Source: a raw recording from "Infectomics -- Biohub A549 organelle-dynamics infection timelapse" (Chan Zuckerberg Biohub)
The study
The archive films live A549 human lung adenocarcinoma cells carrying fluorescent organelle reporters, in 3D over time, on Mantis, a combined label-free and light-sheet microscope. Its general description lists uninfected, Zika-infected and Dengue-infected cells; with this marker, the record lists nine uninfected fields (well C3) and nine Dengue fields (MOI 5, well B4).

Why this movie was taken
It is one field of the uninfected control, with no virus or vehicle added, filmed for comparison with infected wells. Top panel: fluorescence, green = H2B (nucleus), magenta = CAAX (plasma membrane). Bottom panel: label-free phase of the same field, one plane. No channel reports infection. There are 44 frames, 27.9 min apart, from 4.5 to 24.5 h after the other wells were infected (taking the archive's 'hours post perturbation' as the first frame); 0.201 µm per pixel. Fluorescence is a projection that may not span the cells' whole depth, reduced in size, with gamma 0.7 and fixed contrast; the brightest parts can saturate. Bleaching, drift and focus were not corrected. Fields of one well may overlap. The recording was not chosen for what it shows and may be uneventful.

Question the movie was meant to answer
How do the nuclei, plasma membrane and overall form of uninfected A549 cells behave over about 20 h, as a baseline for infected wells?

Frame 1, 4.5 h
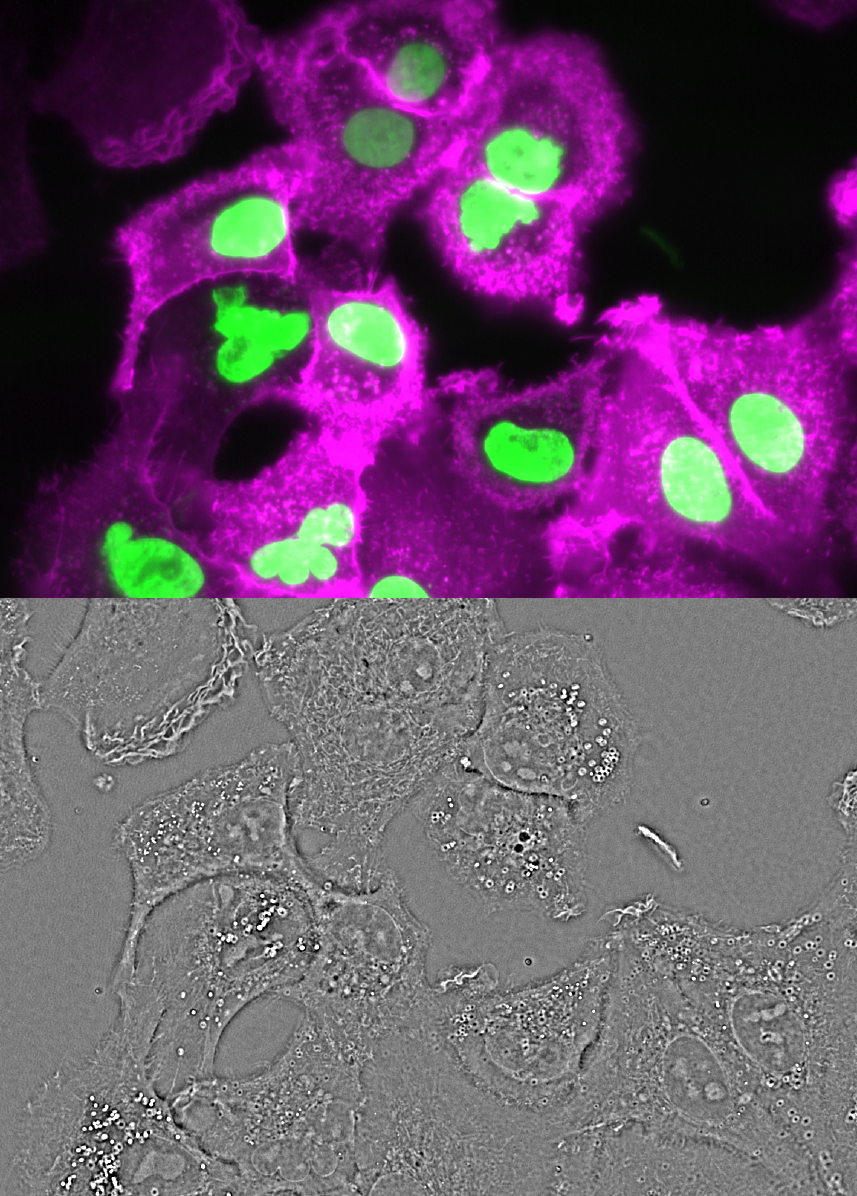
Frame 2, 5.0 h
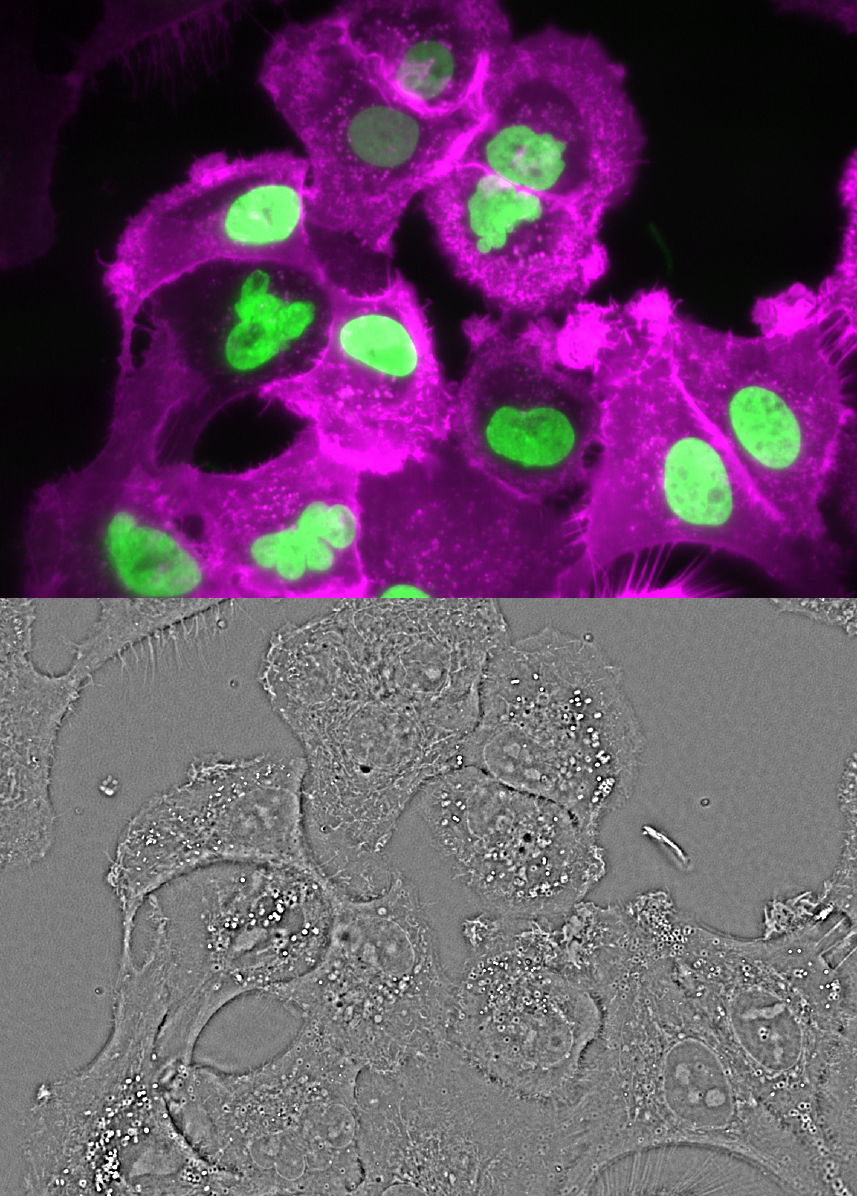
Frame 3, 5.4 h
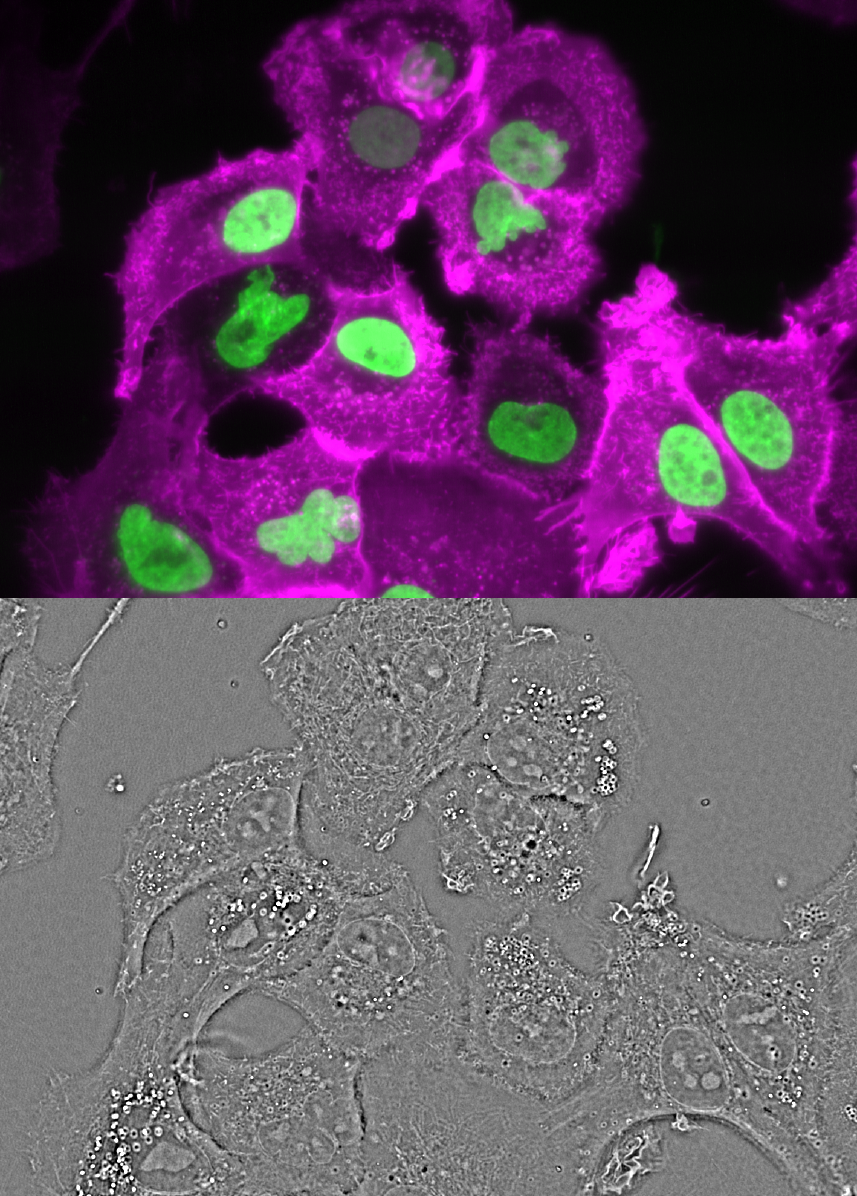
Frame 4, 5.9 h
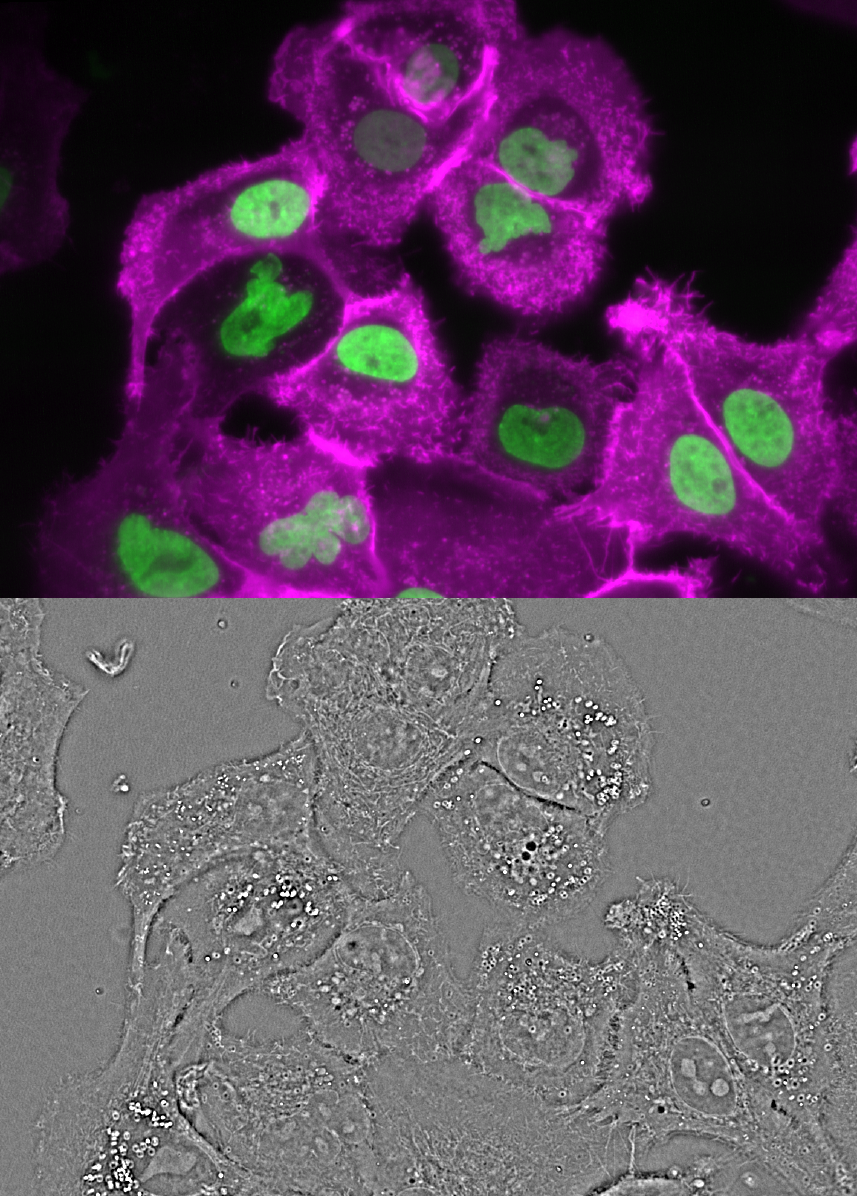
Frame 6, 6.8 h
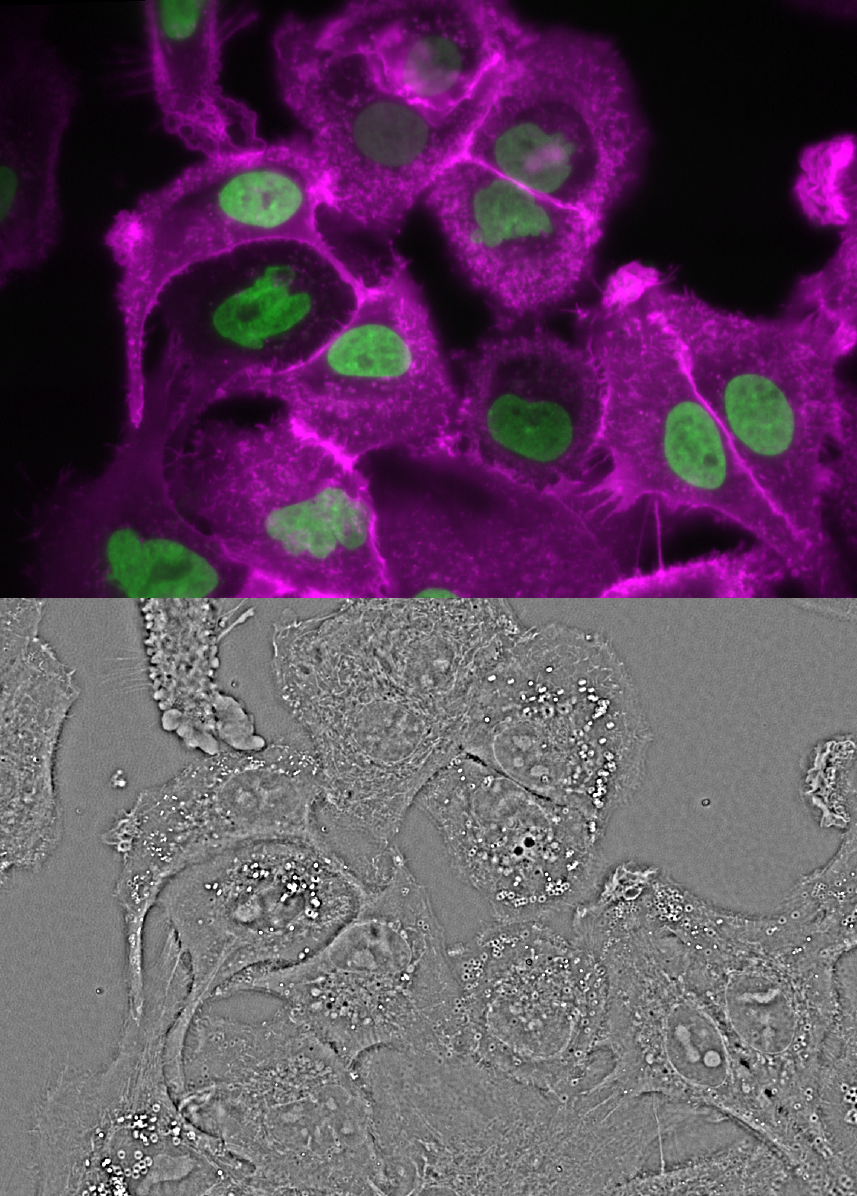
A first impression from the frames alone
Strongly lobed nuclei become smooth ovals over about 10 h without mitosis, in several cells over the same period. Seen: at 4.5-6.8 h the clustered nucleus has several distinct lobes. It is more compact by 10-11.5 h, and close to a plain oval from about 12-14 h onward, with no condensation or division in between. The granule-rich cell's lobed, clefted nucleus also smooths by about 11-14 h, and the lower ragged nucleus loses its projections by about 9-12 h. The lobes remain clear after the early H2B saturation has passed (5.9-7.3 h), so saturation alone does not create them. Known: nuclear outline depends on lamina, chromatin, cytoskeletal forces and cell spreading. Inference: much of this dysmorphia is reversible in interphase rather than a fixed result of faulty division, and a shared earlier disturbance such as plating, handling or light may be relaxing. Lobed nuclei early in an infected well would then not be a virus effect. Dimming and focus drift could hide shallow lobes later.

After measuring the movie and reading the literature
Some lobed nuclei partly smooth without dividing
In uninfected lung cancer cells, three of six strongly lobed nuclei ended the film less lobed without visibly dividing, one smoothed and then became lobed again, and two kept their lobes, so nuclear lobing can change within hours but a shared recovery is not shown.

First, what could not be tested. The projection may hide lobes that fold above or below one another, and only raw stacks could show this. Plating time and light dose are unknown, all uninfected fields come from one well, and no marker reports lamina or cytoskeleton. So the cause is untested.

What is seen: of three nuclei named by the first reader, one smooths lastingly but partly, one transiently, and one is not supported. The clover-shaped nucleus goes from solidity 0.90 to 0.94 by about 12-14 h and 0.96 at the end, against 0.97-0.985 in oval controls. It keeps about three lobes and a cleft for most of the film, so it is not a plain oval. No rounding or condensation is visible. Bleaching is heavy, but dimming early frames does not reproduce the rise, and the blur that would do so softens the edge far more than observed. The granule-rich cell's nucleus draws in its horns (0.956 at about 10-12 h), then grows a tail and notches (0.90-0.93). The third nucleus is cut by the frame or, if the upper-right one was meant, stays scalloped to about f30.

Counting severely lobed nuclei in four uninfected fields, three of six end less lobed, one reverses and two keep lobes. In 000002 two smooth while a round neighbour becomes notched. Clear smoothing therefore repeats in one of five other movies; the Dengue fields show only mild changes. Pooled tracks do not change: 28 uninfected, p=0.58; 17 Dengue, p=0.93, with little power for rare nuclei.

Evidence against my reading: of 11 tracks that began below 0.96, nine rose and one fell. Choosing by the end reverses this (3 rose, 6 fell), as selection alone would give, but at the stricter cut-off the lean is still upwards (5 to 1, and 3 to 2). A shared relaxation of the worst nuclei thus remains possible, at about 18%.

The best explanation, about 65%, is ordinary remodelling of individual nuclei plus selection of extreme ones. The nearest opened paper is PMC5527285, where cancer-cell nuclear dysmorphia is dynamic, driven by actomyosin and able to arise without mitosis. PMC10308086 and PMC8730821 explain how folds vanish. New here are only a few time courses in untreated A549; the record is silent.

The residue is a baseline caution: severe lobing occurs without virus and can change within hours.

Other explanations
1) Shared relaxation after plating, handling or light, limited to severely lobed nuclei. About 18%. For: clover, granule nucleus (to f16), and two nuclei in 000002 all smooth over the first hours; 9 of 11 early-lobed tracks rose. Against: re-lobing, nuclei that keep lobes, opposite change in the same field, no pooled change, and the regression-to-mean test. The needed tests (plating time, light dose, other wells) cannot be run here.
2) Lobes turning or folding out of the projection, so only the outline smooths. About 14%. For: the clover's right lobe is dimmer early, its projected area falls about 22%, and the projection may not span the cell. Against: edges stay sharp and clefts visible. Cannot be excluded without 3D stacks.
3) Dimming, saturation or defocus. About 2% for the clover (tested); not separately tested for the 000002 nuclei, whose early frames are bright and partly hazy.
4) Missed mitosis. About 1%. Other mitoses show as rounding at this sampling (f36-f37), and lobe patterns carry over from frame to frame.

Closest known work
PMC5527285 (opened, passages), closest. Same: nuclear dysmorphia in cancer cells is dynamic and can arise in interphase without mitosis (ROCK-inhibitor removal in PPP1R12A-depleted cells), inhibitors restore shape, per-nucleus shape variance over time was measured in xenografts and fell with ROCK inhibition, A549 was among lines sensitive to PPP1R12A loss. Differs: perturbed cells or xenografts. Left as new: only a few hour-by-hour outlines of spontaneous partial smoothing in untreated A549.
PMC10308086 and PMC8730821 (opened, passages): excess lamina area; folds disappear as cells spread. Same: fold loss in interphase. Differs: smoothing with flattening in freshly spreading cells; here the clover's projected area falls.
PMC11647624 (opened, passages): crumpled or lobulated A549 nuclei in fixed cells, vimentin-dependent after TGF-beta; no single-nucleus time course in the passages read.
PMC10497821 (not opened): reversible nuclear infolding in neurons in vivo.
PMC13650492 (not opened): nuclear wrinkles tied to geometry in epithelial cells.

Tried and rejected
Fixed-fraction segmentation failed on late, dim nuclei and merged touching pairs. A watershed split of the upper-right pair also failed, so those two nuclei have no usable solidity. The ovalA control track was lost. Automatic tracks of the granule and pair nuclei gave false dips and were left out; they were still in the pooled test of a check, where a track has to have late values. The 002002 'bleb' and 'waist' tracks probably switch nuclei near f28 and the 000002 'notch' track picked up membrane; none is counted. My first draft counted the 002002 ragged nucleus as a repeat; measured, it starts at 0.970, so it is dropped. Searches found no direct precedent in untreated A549.

